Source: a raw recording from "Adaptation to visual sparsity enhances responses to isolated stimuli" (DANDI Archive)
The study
The authors image genetically targeted neurons of the motion-vision pathways in living, head-fixed Drosophila viewing light and dark patterns, and ask how these neurons adapt to stimulus sparsity, that is, whether contrast changes are rare and isolated or dense. The optic lobe is built of repeating columns; neighbouring columns serve neighbouring points of the visual field.

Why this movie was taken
It is one of many recordings across ON (brightening) and OFF (darkening) pathway cell types. Here Tm1, OFF-pathway medulla cells, express GCaMP6f (brighter = more calcium) in a 2-7-day-old female (w+; R41G07AD/UASGC6f; R74G01DBD/+). One two-photon plane, 930 nm. Top: fluorescence. Bottom: difference from each pixel's median in the clip (grey none, white brighter, black dimmer). First minute of 13 min: 195 frames, 0 to 59.69 s, each averaging 4 raw frames at a stated 13 frames/s (the file also carries a conflicting 3). Background subtracted, smoothed, fixed contrast. Stimulus identity and times, spatial scale and orientation are not recorded. Speckle is photon noise; paired black and white edges may be tissue motion; faint stripes may be stray stimulus light. No motion or bleaching correction was added to the authors' own alignment. The clip was not chosen for its content and may be uneventful.

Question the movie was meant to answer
Does Tm1 calcium change during visual stimulation, and if so where, when and in which direction?

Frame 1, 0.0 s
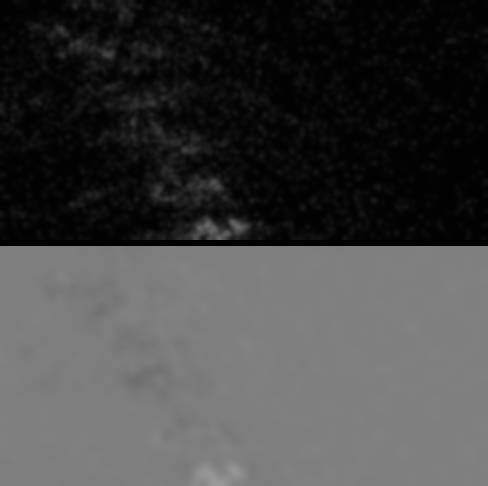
Tm1 neurons carry darkening signals through the fly's optic lobe, with one cell serving each column. From other work, photoreceptors release histamine in light and inhibit lamina cells such as L2. When a point in the scene darkens, this inhibition lifts, L2 depolarizes and excites Tm1 in the medulla. Tm1 then releases acetylcholine onto T5 dendrites in the lobula, where OFF direction selectivity first arises. Depolarization opens voltage-gated calcium channels, so GCaMP6f should brighten when a Tm1 cell's own point of view darkens. The experiment asks how this response depends on whether contrast changes are sparse or dense.

The labelled Tm1 processes form an oblique band of patchy clumps, probably arbors or terminals of neighbouring columns cut by the plane, though the layer is not identified. Calcium is uneven along it: the cluster at the band's cut-off end is the brightest and sits above its own median, while several middle and opposite-end clumps sit slightly below theirs. So raised calcium is local here, as expected if columns see different contrasts, not a population-wide rise. Whether a stimulus caused it is unknown, and because that cluster touches the field edge, tissue drift could contribute. Most of the band is dim, which fits low resting calcium but also weak expression or focus.

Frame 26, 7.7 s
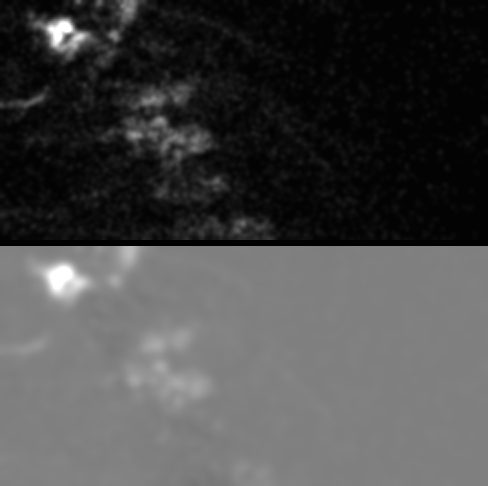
Tm1 cells leave rest and fire two rounds of calcium rise about two seconds apart, each recruiting most of the band. Apart from small fluctuations, the columns stay near their medians until about 4.6 s. By 4.9–5.2 s the clumps toward the cut-off end and in the middle brighten, along with thin neurites, probably axons, on one side of the band; the far-end cluster follows, peaking at 5.5–5.8 s. Calcium then falls everywhere, including in the far-end cluster, which has lost most of its rise by 7.1 s. A second round lifts the cut-off clumps weakly at 6.8–7.1 s and the middle ones at 7.4 s. At 7.7 s the far-end cluster is at its brightest, the middle clumps are still raised and the cut-off end is already back near median.

The far-end cells carry by far the largest signal and rise last in both rounds, so drive differs in strength and timing between columns. These clumps brighten in place without matching dark edges, so calcium entry explains this better than drift. It also shows that the middle clumps' earlier dimness was largely low calcium, not only weak expression or focus. Two similar rounds could reflect repeated darkening of the columns' points of view; spontaneous or shared network input remains possible.

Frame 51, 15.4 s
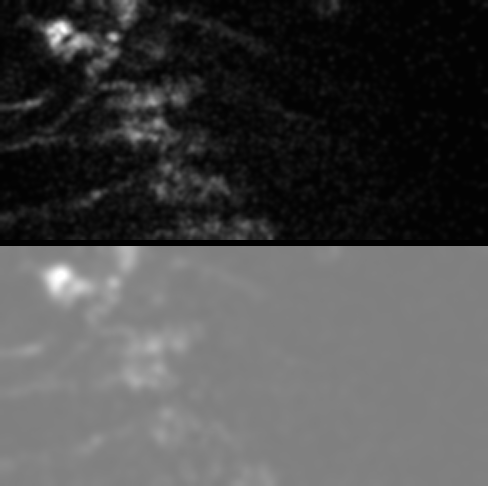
Tm1 columns are now driven in a shared rhythm, with one round of calcium rise about every two seconds. The far-end cluster shows it best: peaks at 7.7, 9.8, 11.8 and 13.8 s alternate with troughs at 8.9, 11.1, 12.9 and 15.1 s. The troughs stay somewhat above its rest, so one calcium rise has not cleared fully, and GCaMP6f has not fully decayed, before the next begins. The clumps at the cut-off end and in the middle follow the same beat but reach their peaks earlier, by about 0.6 and 0.3–0.4 s. At 15.4 s the next round is under way, with most clumps moderately raised and several thin processes lit, suggesting that calcium rises along the axons as well as in the arbors.

The strength of each column's response changes from round to round. Around 11.7 s one middle clump flares well above its neighbours, although it had barely responded at 9.2 s, so columns a short distance apart receive different drive on a common clock. Such a regular beat is more easily explained by repeated light-dark alternation or a drifting periodic pattern than by irregular spontaneous firing, though the stimulus is unknown. The changes are rises and returns, with no marked drop below median.

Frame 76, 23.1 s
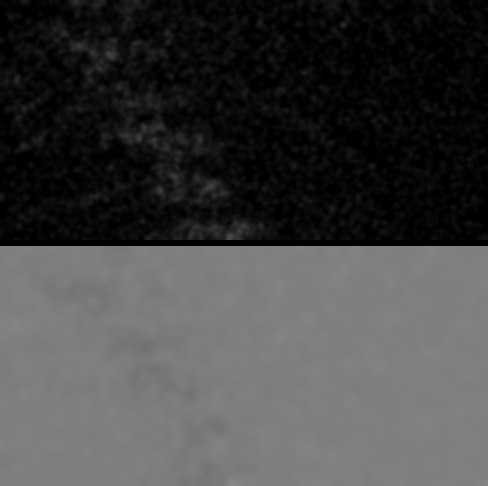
Tm1 columns complete the rhythmic train and then fall silent. The round under way at 15.4 s peaks in the far-end cluster near 16 s, and a last one begins in the clumps near the cut-off end at 16.9–17.2 s. It reaches the far-end cluster at 17.8 s, when one middle clump that had been weak at 15.4 s also flares. Counting from 5 s there have been seven rounds, about 2.05 s apart, and no column group shows a steady decline across them. By 19.1 s only the far-end cluster and its neighbour stay raised, and by 20.6 s they have settled too.

The forked neurite beside the far-end cluster brightens in both rounds; the neurites farther along the band do so strongly at 15.1–15.4 s and weakly at 17.2–17.5 s, so axonal calcium follows the beat as well. In a second fly's Tm1 cells, seven rounds occur at nearly the same times, which makes a shared visual stimulus far more likely than spontaneous or network rhythm.

After a small rise at 21.8–22.2 s, largest in spots at the field edge beyond the far end and weaker in the edge cluster, much of the band sits slightly below median at 23.1 s. This probably reflects resting calcium between drives; weak inhibition by brightening, or a slight focus shift, is possible.

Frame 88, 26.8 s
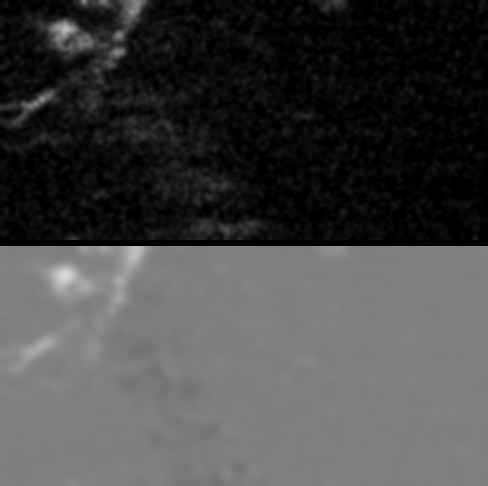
Tm1 calcium stays low for about three seconds, then rises abruptly in the cells at the far end of the band. From 23.1 to 26.2 s the clumps sit steadily just below their medians, so this is probably the resting level between drives, with no need to invoke active inhibition.

At 26.8 s, within about 0.3 s, the rounded far-end cluster, a thick beaded process and a forked neurite shine brightly, while the middle and cut-off end remain low. These shapes match the ones that lit in the earlier rounds of activity, in the same places, so a strong calcium rise in a few cells explains them better than new tissue moving into the plane. GCaMP6f rises fast enough for this, and the neurite's early brightening suggests calcium in axons as well as arbors. A faint patch well off the band also brightens, perhaps another labelled process. Some sideways brain movement accompanies the onset and could alter outlines, but would hardly light the same structures again. Whether this is a local darkening or the start of something wider cannot be told from this moment alone.

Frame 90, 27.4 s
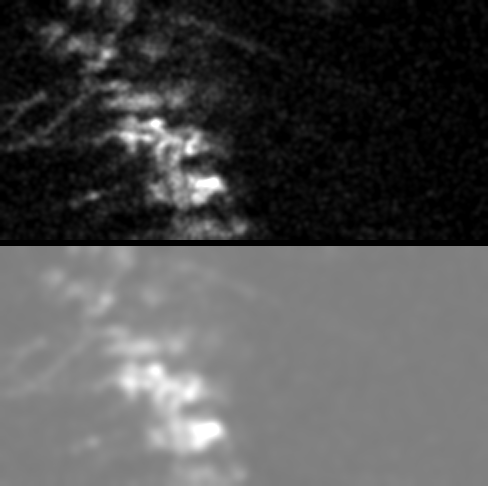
A strong calcium rise now passes along the band of Tm1 columns, starting at the far end and moving toward the cut-off end. By 27.1 s the far-end clumps and the nearest middle ones are bright while the rest of the band is still near or slightly below median. By 27.4 s the far end is fading as the later middle clumps peak, the brightest lying toward the cut-off end, where calcium is only modestly raised. Thin neurites beside the band light up too.

Because neighbouring columns view neighbouring points, an edge or bar sweeping across the scene would produce this order. A second fly's Tm1 band shows a wave at nearly the same moment and also in sequence, so a shared visual stimulus is much more likely than spreading network activity. The forked neurite and rounded mass stay roughly in place while fading, as expected for calcium entry and clearance. Horizontal smearing at 27.1 s and changed clump outlines mean that some tissue movement probably contributes. Since Tm1 responds to OFF and not ON bars in other work (PMC8371135), a dark edge or bar is the likeliest drive, though the stimulus itself is not recorded.

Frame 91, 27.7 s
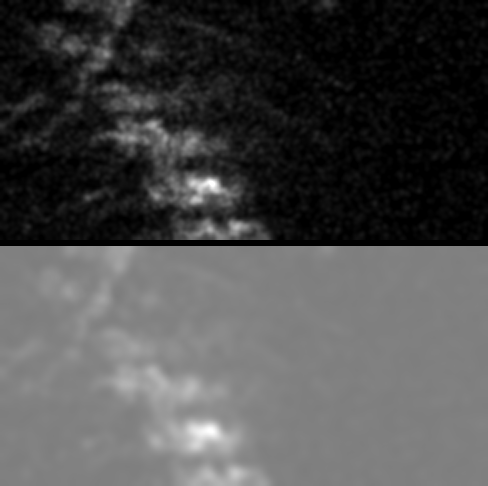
The calcium rise in the Tm1 columns has now reached the cut-off end of the band and is decaying behind it. Over 0.3 s the middle clumps lose much of their brightness and the strongest late-peaking cluster starts to dim and shrink, while the edge cluster beyond it brightens a little further to a modest peak. The forked neurite and thin side processes fade too. Comparing when each end reaches half of its peak, the rise crossed the visible band in roughly 0.7 s.

Most clumps fade nearly in place, which fits calcium channels closing, extrusion and buffering clearing calcium, and GCaMP6f's fast decay. Opposite changes at the two ends of the band also favour successive activation over a uniform brightness change. An edge or bar sweeping across neighbouring columns remains the likely cause, and such ordered Tm1 output is what T5 cells could use to detect direction. A linear process off the band, visible from 27.1 s and brightest at 27.4 s, is already fading, so it took part in the same wave. Outlines still shift, so movement or a tilting focal plane may add to the change.

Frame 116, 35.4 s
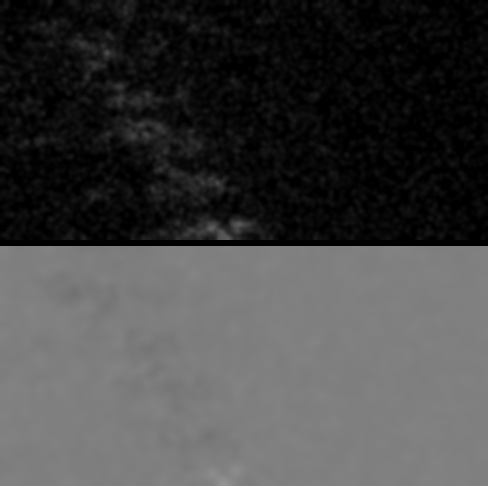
The Tm1 columns clear the strong calcium wave, with a weaker second rise on its tail, and return to small, local transients. The middle clump nearest the far end had fallen steeply by 27.7 s but rises again at 28.0–28.3 s, and parts of the cluster beside the cut-off end follow at 28.3–28.6 s. These cells were therefore probably driven a second time, in the same order as the wave. By 28.9 s the band has lost most of its brightness, the forked neurite and linear process have gone, and only these two clumps stay slightly raised.

Weak rises then come and go in single middle clumps, at 30.2, 32.9 and 34.2 s. A thin neurite leading toward the first clump brightens with its second rise at 28.0–28.3 s, so it may be that column's axon; its changes later are too small to judge. At 35.4 s no clump stands clearly above its median.

The band rests slightly below median, as before, with no deep undershoot suggesting strong inhibition. Weaker or smaller darkenings could explain these modest signals; adaptation cannot be judged without the stimulus.

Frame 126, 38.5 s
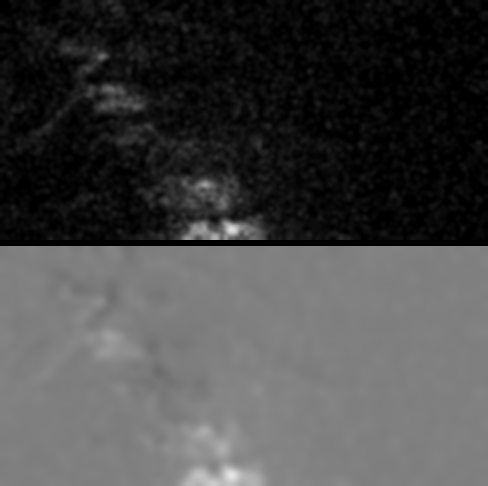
Tm1 columns leave rest one or a few at a time, then calcium rises strongly at the cut-off end. The first middle clump flares at 36.3 s and is back near baseline by 36.9 s, so its calcium comes and goes within about 0.9 s. The far-end arbor rises slightly at 37.5 s, and the first middle clump again and more strongly at 37.8–38.2 s. By 38.5 s that clump is fading, while the edge cluster and its neighbour have brightened strongly.

The clumps between these groups stay at or below median, so the two rises are separate events rather than one continuous front. The small one is probably a local darkening. The large one could be either a local darkening or the start of a wave entering from the cut-off end, opposite to the one at 27 s; spread to the middle columns would distinguish them. The thin neurite brightens with the first middle clump at 37.8–38.2 s, strengthening the idea that it is that column's axon. Dark borders beside the far-end and middle clumps suggest slight tissue movement, but this would hardly explain the large rise at the cut-off end.

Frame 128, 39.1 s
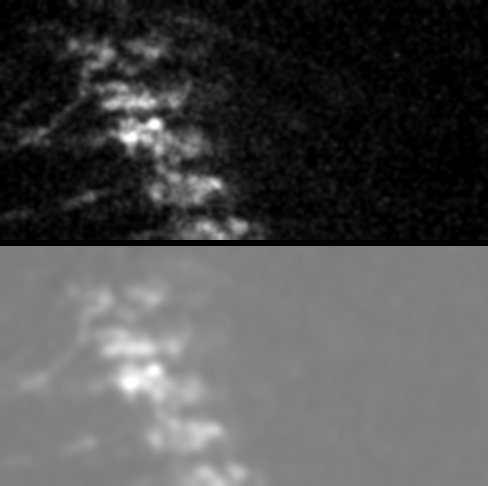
A second calcium wave is crossing the Tm1 columns, this time from the cut-off end toward the far end, opposite to the 27 s wave. The edge cluster and its neighbour, already rising at 38.5 s, are brightest at 38.8 s as the next middle clumps begin to brighten. By 39.1 s the first two have dimmed, the middle clumps nearer the far end have become the brightest, and the far end is rising too. The strong rise at 38.5 s was therefore the start of this wave.

The same columns active in either order suggest edges or bars sweeping in opposite directions, which fits other work showing that T5 is the first OFF-pathway cell to extract direction, from non-selective inputs (PMC6917495). A second fly's Tm1 band shows its wave at the same time and also in the order opposite to its first one, so a shared stimulus is far more likely than network waves. Neurites beside the band light up at different times, probably as axons of successively active cells. Clump outlines shift at 38.8 s, so movement contributes, but would hardly produce this handover alone.

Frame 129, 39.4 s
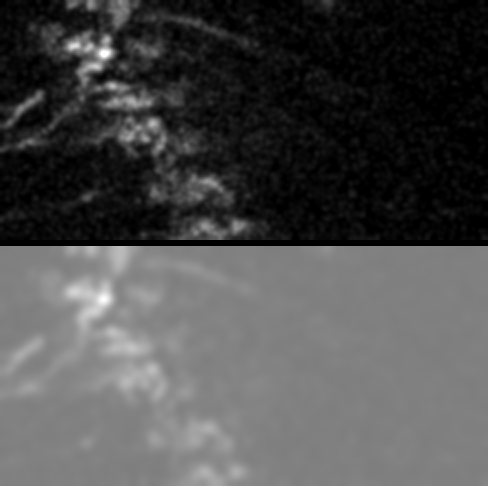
The second wave of Tm1 activity has reached the far end of the band, as calcium falls in the columns behind it. Within 0.3 s the far-end cluster becomes the brightest, with clumps beyond it at the field edge also lighting up, while the brightest middle cluster dims almost in place to a group of small spots, probably arbor branches or varicosities. The edge cluster keeps falling but is still modestly raised. Comparing half-rise times, the crossing took roughly 0.8 s, close to the first wave but in reverse.

The forked neurite beside the far end lights up now, and a linear process extending off the band, which began to brighten at 39.1 s, reaches its peak. Both also lit in the first wave. Their link to far-end activity in both directions favours calcium in nearby cells over chance movement, though a focus shift could still contribute. Edges or bars sweeping in opposite directions at similar speed would probably explain both waves.

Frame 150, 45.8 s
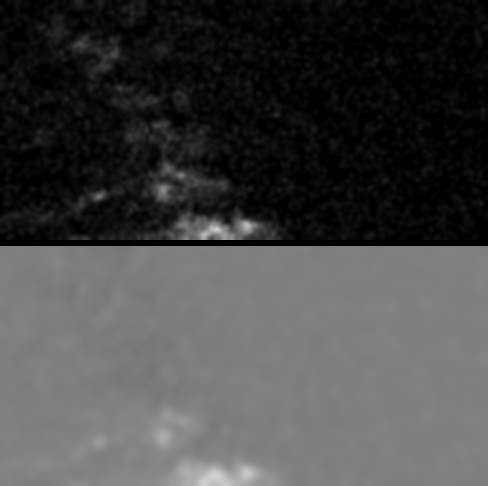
The Tm1 columns clear the second wave, return to isolated transients, and then start a strong rise at the cut-off end. Decay is not smooth: at 39.7–40.3 s part of the edge cluster's neighbour stays well raised and a middle clump rises again, as in the weaker second rise after the first wave. By 41.5 s most of the band is at or slightly below median and the linear process has gone. A middle clump then rises weakly with a neurite leading to it at 42.5 s, and the far-end arbor flares nearly alone at 43.7–44.0 s, mostly faded by 44.9 s. The thin neurite assigned to the first middle clump stays dark during that flare, so it does not appear to serve the far-end arbor.

The edge cluster rises from 45.2 s, and by 45.8 s it is bright, along with part of its neighbour and a beaded neurite leading toward it, probably an axon. The neighbour's active part is not the part that stayed raised at 39.7–41.5 s, so this clump may contain more than one cell's processes, though a focus shift could mimic that. This resembles the start of the second wave, but could equally be a local darkening; spread toward the far end would distinguish them.

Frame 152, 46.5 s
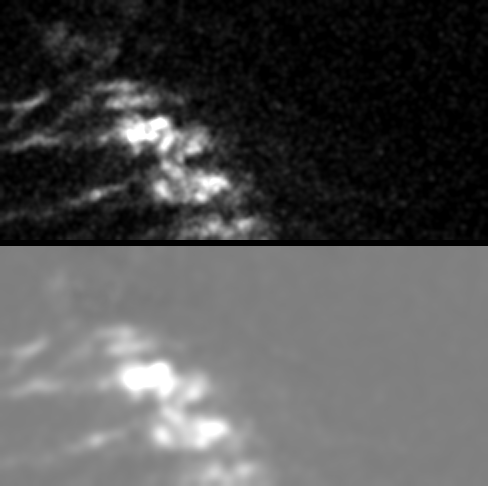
A third calcium wave is crossing the Tm1 columns, again from the cut-off end toward the far end, which settles the question left at 45.8 s against an isolated local darkening. By 46.2 s calcium has filled the edge cluster's neighbour and peaked in the edge cluster. By 46.5 s the edge cluster has dimmed to about half, the neighbour is still near its peak, one middle clump has become equally bright, the next ones are rising, and the far end is still near median. The middle columns reach half-peak about 0.4 s after the edge, much as in the second wave. A second fly's Tm1 band also shows a large response around this time, travelling the same way as its second wave, so a repeated visual sweep is very probable, although the stimulus is not recorded.

The neurite leading to the neighbour rises and falls with it, while others light up later with the middle clumps, strengthening their reading as axons of successively active cells. The forked neurite lights now too, before the far-end clumps, so it does not simply belong to them. Because the whole neighbour clump lights up at 46.2 s, its partial activity earlier is weak evidence for separate cells. The clumps largely keep their places, favouring calcium entry over drift.

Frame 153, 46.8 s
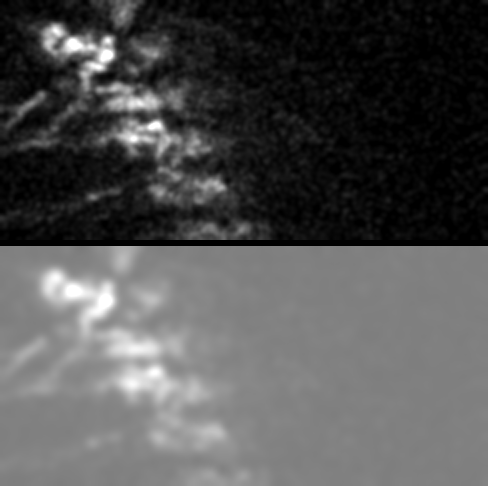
The third calcium wave has reached the Tm1 columns at the far end of the band while the columns behind it are already recovering. Within 0.3 s the far-end cluster goes from near median to the brightest, the clump next to it rises moderately, and the dominant middle clump dims in place to a few bright spots. Columns nearer the cut-off end fade further, with the axon-like neurite leading toward them. By half-rise times the crossing took about 0.7 s, close to the second wave in direction and pace. This repeatability, and the matching wave in a second fly, point to a recurring visual sweep rather than irregular spontaneous activity.

The short process beyond the far end appears again, as it did during far-end activity in both earlier waves. That recurrence favours calcium in a nearby labelled cell over chance drift, though movement locked to the stimulus could also repeat. A thin strand now appears to join the far-end cluster to the side neurites. It is doubtful that this is the cluster's axon, because the side neurite stayed dark when the far-end arbor flared alone at 43.7–44.0 s and has brightened with the first middle clump instead.

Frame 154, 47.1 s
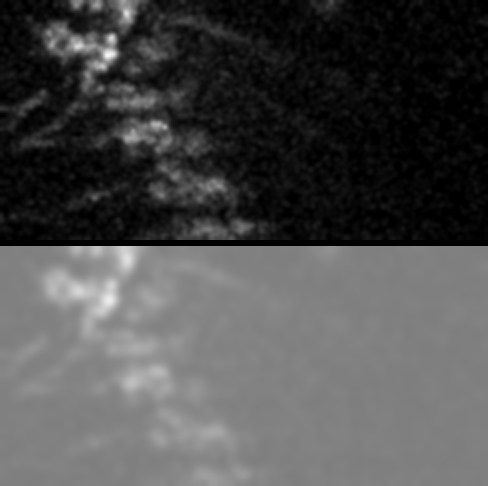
The third calcium wave is now passing out of the visible band of Tm1 columns. Within 0.3 s the far-end cluster dims in place, while the short process beyond it and neighbouring spots at the field edge brighten, so activation probably continues into columns outside the view. The middle clumps and their axon-like neurites fade together without moving much, as expected when calcium entry has stopped and clearance dominates; the edge cluster stays modestly raised, little changed.

The linear process off the band also brightens to its peak, for the third time around a wave. Its relation to far-end activity is not simple: it peaked about 0.5 s after the far-end cluster in the first wave, close to it in the second, and now about 0.3 s after it. It keeps closer company with the spots at the field edge, and it also brightened weakly in step with the earlier rhythm, so calcium in a labelled process is likelier than chance movement. It may belong to a cell viewing another point, although small repeated movements into the plane remain possible.

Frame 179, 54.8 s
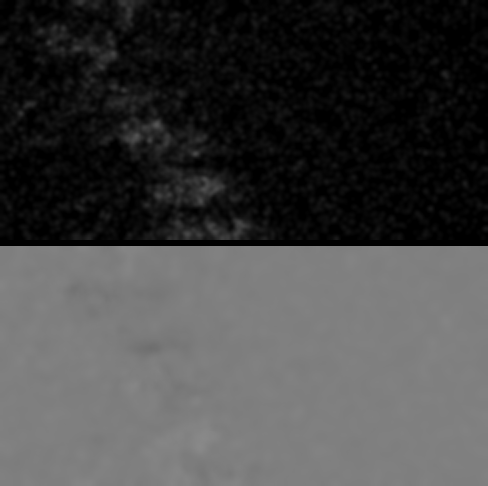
The Tm1 columns clear the third wave, give a few local transients, and settle back to rest. By 48.3 s calcium has fallen steeply along most of the band, and the linear process and most axon-like neurites have faded with it; spots at the field edge beyond the far end are slower. The edge cluster and a middle clump, which had returned nearly to median, then rise modestly again at 48.6–49.2 s, perhaps from weak further drive.

The middle clump nearest the far end brightens at 50.5 s together with the thin neurite leading to it, the short process beyond the far end and, less strongly, a neighbouring middle clump. It peaks at 50.8 s, is fading at 51.1 s and is nearly at baseline by 52.3 s. Shared timing again suggests that the neurite is this column's axon, and the limited spread fits a small local darkening better than a sweep. A weaker rise of the same clump follows at 52.9 s.

By 54.8 s the far end and this clump sit marginally below median, much like earlier rests. The strong wave thus leaves no clear undershoot, so stopped calcium entry and clearance are enough to explain the decline; slight tissue shifts could add the faint dark patches.

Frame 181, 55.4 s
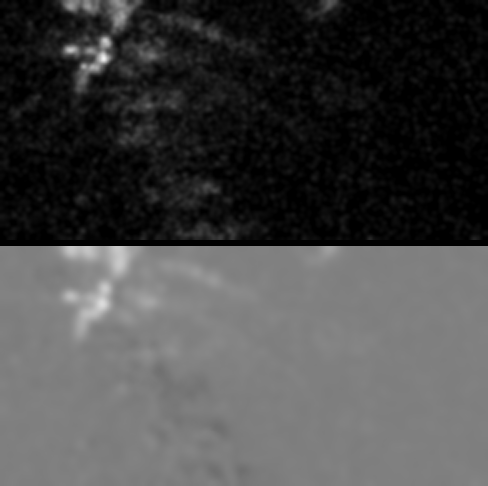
The Tm1 processes at the far end of the band have switched from rest to a strong calcium rise. At 55.1 s only spots at the field edge beyond the far end, and faintly a patch well off the band, have begun to brighten. By 55.4 s a beaded, branching arbor beside the far end is bright, together with the field-edge spots and the linear process off the band, while the middle clumps stay near median and the cut-off end slightly below it. An edge or bar arriving from the far-end side, opposite to the second and third waves, would probably begin this way; spread toward the cut-off end would support that.

The onset resembles that of the first wave at 26.8 s in its side of origin, its thick beaded process and its off-band patch. It differs in cells: the rounded cluster and the forked neurite that were bright then are still near median now. Which cells lead therefore varies, as expected if the sweep does not take exactly the same path or if movement slightly changes the plane. A tissue shift of this kind does accompany the onset, and dim middle clumps change outline. The linear process now leads the rounded cluster, so its timing does not follow a fixed lag.

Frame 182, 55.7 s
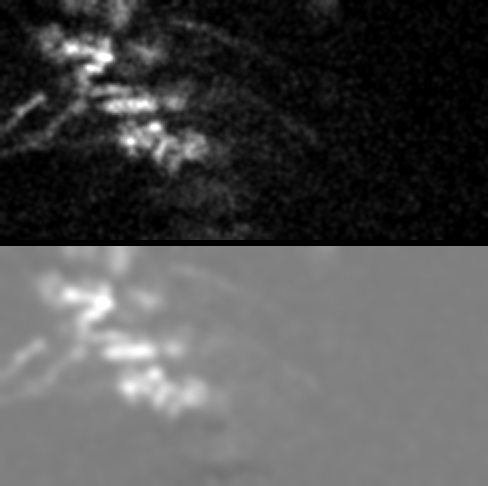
The fourth wave is now spreading through the middle Tm1 columns toward the cut-off end, which supports the far-end origin I proposed at 55.4 s. Within 0.3 s two neighbouring groups of middle clumps rise from near median to bright, while the columns closer to the cut-off end stay at or slightly below theirs. The far-end arbor is still brightening and the rounded cluster beside it has only now lit up, but the spots at the field edge are already fading, so calcium is clearing behind the front. This repeats the direction of the 27 s wave, and a second fly's Tm1 band also starts a wave from the same side as its first at about this time, so a repeated visual sweep is very probable, though the stimulus is not recorded.

A thin neurite appears to continue from the base of the branching arbor away from the band. It lights together with the middle clump nearest the far end, as it has before, so it is more likely that column's axon passing close by than the far-end cell's. One middle clump is stretched sideways, much as at 27.1 s, so tissue movement probably accompanies this phase; it would not readily explain such large rises across several columns.

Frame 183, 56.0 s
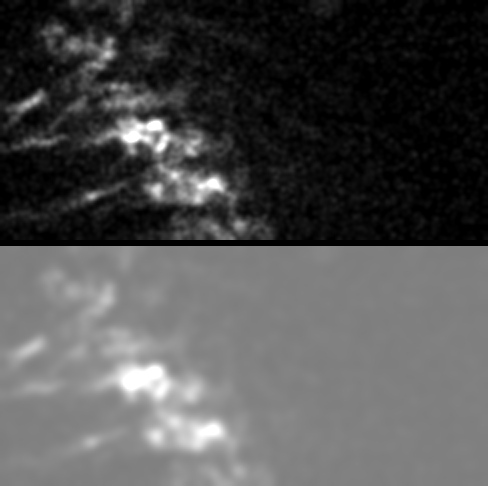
The fourth wave has moved on to the Tm1 columns next to the cut-off end while those behind it recover. Within 0.3 s the edge cluster's neighbour rises from near median to bright and the edge cluster begins to follow, while the far-end arbor and the nearest middle clumps fade. The middle clump between them is still climbing, and its two brightest spots stay in place, so calcium entry explains this better than drift. About 0.6 s after the strong far-end rise, the wave has reached much the same stage as the first wave at 27.4 s. A similar edge or bar sweeping the same way is therefore probable.

Neurites leading to the two active clumps brighten with them as the thin neurite of the first middle clump dims, again suggesting axons of successively active cells. The linear process off the band has lost more than half its signal with the far-end arbor. The forked neurite, by contrast, is at its brightest now, together with the still-climbing middle clump and after the far end has faded, so it probably belongs to another cell than the far-end arbor. The sideways stretch has gone, consistent with brief movement.

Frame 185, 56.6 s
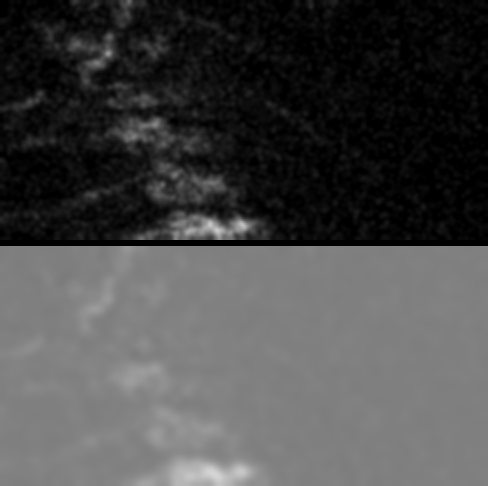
The fourth Tm1 wave has reached the cut-off end of the band and is now decaying everywhere in view. By 56.3 s the edge cluster jumps from modestly raised to the brightest, while its neighbour and the middle clump lose much of their signal in place. By 56.6 s those two are only slightly above median and the edge cluster is itself fading. By half-rise times the crossing took about 0.7–0.9 s, close to the first wave in direction and pace. Two waves each way at similar speed, matched in time and order by a second fly's Tm1 cells, make a repeated visual sweep far more probable than network activity.

The neurite leading to the neighbour dims in parallel with that clump at 56.3 and 56.6 s, so calcium in the probable axon and arbor is cleared at a similar rate. The fall is fast and shows no drop below median, so stopped entry and clearance suffice. A process beside the edge cluster stands out at 56.3–56.6 s; it could be its axon or a small shift.

